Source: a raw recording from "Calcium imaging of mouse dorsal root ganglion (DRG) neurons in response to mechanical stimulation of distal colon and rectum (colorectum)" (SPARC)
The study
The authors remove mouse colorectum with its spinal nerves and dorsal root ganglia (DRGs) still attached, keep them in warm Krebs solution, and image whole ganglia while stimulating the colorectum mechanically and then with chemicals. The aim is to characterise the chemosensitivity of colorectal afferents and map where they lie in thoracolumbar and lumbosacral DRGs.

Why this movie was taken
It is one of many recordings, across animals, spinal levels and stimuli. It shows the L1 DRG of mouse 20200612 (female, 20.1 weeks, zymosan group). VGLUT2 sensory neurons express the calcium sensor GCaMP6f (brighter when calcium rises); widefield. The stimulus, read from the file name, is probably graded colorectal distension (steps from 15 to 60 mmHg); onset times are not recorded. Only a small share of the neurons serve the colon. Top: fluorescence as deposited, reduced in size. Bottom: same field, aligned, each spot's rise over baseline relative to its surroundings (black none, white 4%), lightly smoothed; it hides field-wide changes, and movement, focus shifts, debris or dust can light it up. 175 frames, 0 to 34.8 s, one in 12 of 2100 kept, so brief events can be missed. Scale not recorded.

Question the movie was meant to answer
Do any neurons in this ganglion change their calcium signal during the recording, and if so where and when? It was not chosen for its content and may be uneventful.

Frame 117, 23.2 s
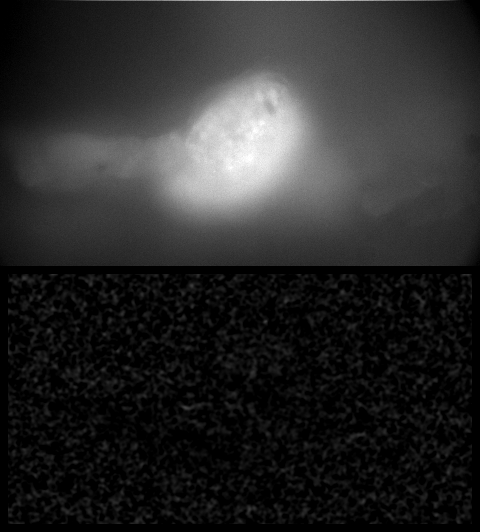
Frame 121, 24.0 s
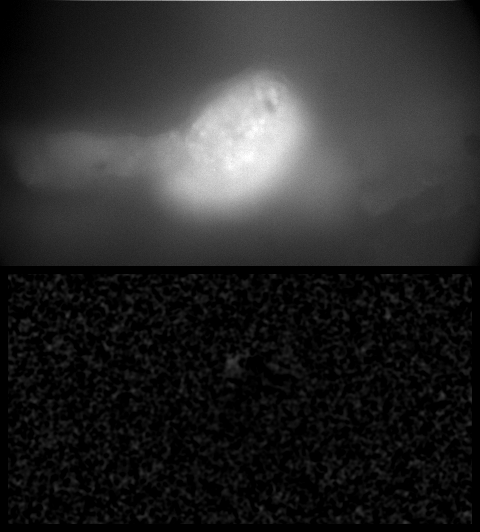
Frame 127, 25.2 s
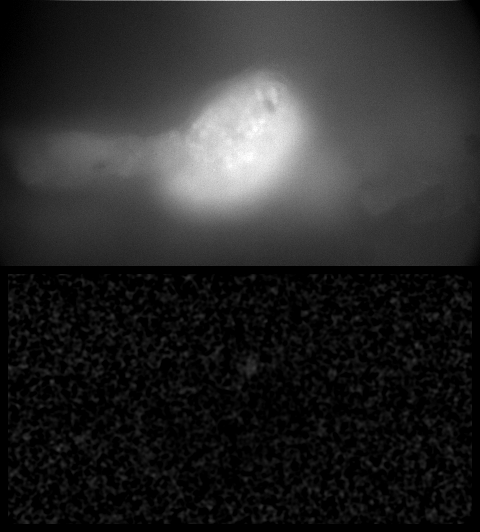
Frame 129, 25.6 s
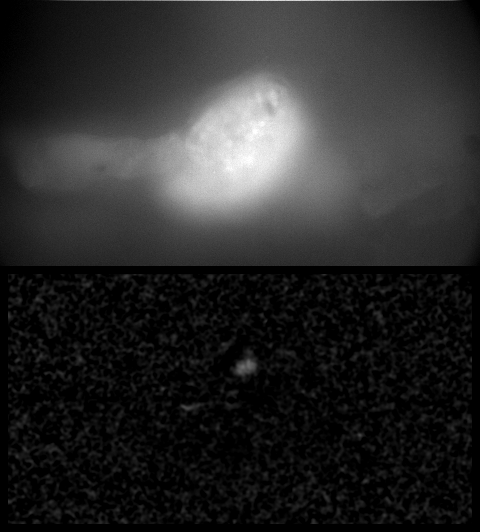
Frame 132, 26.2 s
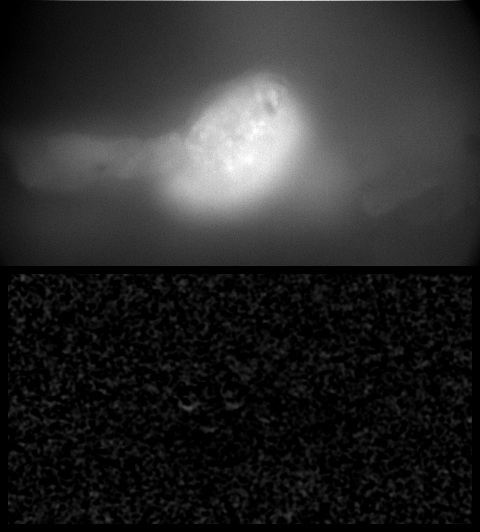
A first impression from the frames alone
A mid-ganglion neuron flashes once in the gap between the third and fourth steps. Seen: a compact spot jumps about 1.3% at 24.6 s, is below half by 24.8 s and is gone at 25.0 s, while the ganglion is still and no loss lies beside it. My notes record that a same-sized spot flashes repeatedly here during shear. Inference: it is a real cell, possibly a colorectal afferent better driven by lining shear than by sustained stretch. It fires about 0.8 s after the apparent release, and one event can't establish a cause.

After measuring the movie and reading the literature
One nerve cell flashes between stretches of the gut
A single nerve cell in a mouse spinal ganglion gave one brief, real flash just after the third of four gut-stretch steps ended, and a cell at the same spot flashed in five bouts in one recording with fluid running along the gut lining, but what triggers the cell is not established.

What fails comes first. The cause of this flash is not shown, and the cleanest test of the suggested cause came out weak. In the one shear recording where the spot is active, 5 of 5 bouts fall during flow, but flow fills so much of the movie that shifting the flashes in time does as well in 25% of cases. They stop about eight seconds before the flow does, and the second shear recording shows none. Whether the cell serves the colon cannot be tested here.

The flash itself is real. In the deposited fluorescence one compact spot rises 1.95% at 24.6 s, is 1.41% at 24.8 s and is gone at 25.0 s, against noise of 0.27%. It tops a blind search of the ganglion and survives without registration. The tissue had finished moving after the release and did not move again until 25.6 s. The first reader's decay was slightly too fast.

A spot at the same place supplies five of eight blind detections in the shear movie, after the two recordings were registered with a local match of 0.998. The fitted centres agree to about one pixel, though the sideways gap is about two standard errors, so an overlapping neighbour remains possible. The same sensor position in another ganglion gives no flashes, only one dip, which argues against dust.

The cell shows no rise in any of four steps, while the same analysis finds distension-following cells in L6 of this mouse. This, with the shear flashes, would fit the laboratory's definition of a mucosal afferent: shear yes, distension no. Pooling both Lyr1 recordings, 5 of 6 bouts lie in flow, P about 0.01, but the bouts were counted after looking. Sporadic firing is about as likely, and such activity is known in somatic ganglia of inflamed mice. In the other layer the site is silent in both recordings. I earlier called it out of focus; fine contrast there is only about 17% lower, so this silence counts against reliable flow driving.

The gap flash followed one of four releases here and none of three detected in the other distension recording. Flow from emptying is possible but unlikely on this evidence. Mucosal afferents are described as silent at rest and only about 4% of the mouse splanchnic mechanosensitive supply, and thoracolumbar ganglia were already surveyed by this laboratory. What is left as new is one cell and one between-step flash. Full-rate frames, repeated releases and an unstimulated baseline would decide the cause.

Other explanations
(1) Sporadic ongoing firing, colonic or not, about 45% for the cell and about 75% for this gap flash: for, 1 flash in 34.8 s, circular-shift P=0.25, firing ends about 8 s before flow, 0 flashes in Lyr2 shear. Against, 5 of 6 bouts in flow.
(2) Off-response or outflow shear as the colon empties, about 20% for this flash: for, 0.8-1.0 s after release; against, 1 of 4 releases, and windows of 1.2 s after four releases already cover about 14% of the movie (arithmetic).
(3) Distension afferent: no rise in 4 of 4 steps. Under 5%.
(4) Motion, focus or dust: still frames; no dy correlation (0.18 main, 0.05 shear); no negative events; present without registration; no flashes at that sensor pixel in L6, though one dip of -1.29%. About 2%.
(5) Noise: first in the blind search, and at the shear cell's place. Under 1%.
(6) A second, overlapping cell: widefield cannot exclude it; the x centres differ by about two SE. About 8%.

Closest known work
Nearest: PMC7991386 (opened): same laboratory, method, stimuli and class definition, including thoracolumbar ganglia. Left as new: only one L1 cell's single between-step flash, cause unknown. PMC6513768 (opened): lumbosacral DRG; mucosal 29% of L6; one spike usually >3%, returning in 1-2 s, so this flash is smaller and shorter than usual. PMC6288476 (opened, review): mucosal afferents generally silent at rest, brief burst to light stroking, insensitive to distension; only 4% of mechanosensitive mouse splanchnic afferents, which lowers the prior for a mucosal cell in L1. PMC11017743 (opened): spontaneous calcium transients in L4 DRG neurons of inflamed mice; supports the sporadic rival. PMC13462357 (opened): bladder mucosal afferents, stretch-insensitive, with measured spontaneous firing; different organ.

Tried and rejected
Could the processing have made it? Registration: no, present unregistered (+1.55%). The lower panel's smoothing: no, the top panel shows it. Lossy video smear: lag-1 noise correlation -0.14 and 0 identical frames. One-in-12 sampling cannot create it but can hide events, so bout counts are lower bounds and the transient's shape (2 frames) is poorly resolved. Running-median baseline: step means were taken without it.
Rejected: wrong 8-row offset, a false null; Lyr2 as a simultaneous second camera (steps about 3 s later, brightness differs); motion or focus as cause.
Positive control: the same search finds distension responders in L6 of this mouse (to 5.4%, z 16) and strong fluctuations in 20200907.
Withdrawn from my first version: 'probably out of focus' in Lyr2 (only 17% lower fine contrast) and 60% for a flow-driven mucosal afferent. Searches for colonic off-responses returned no direct match.

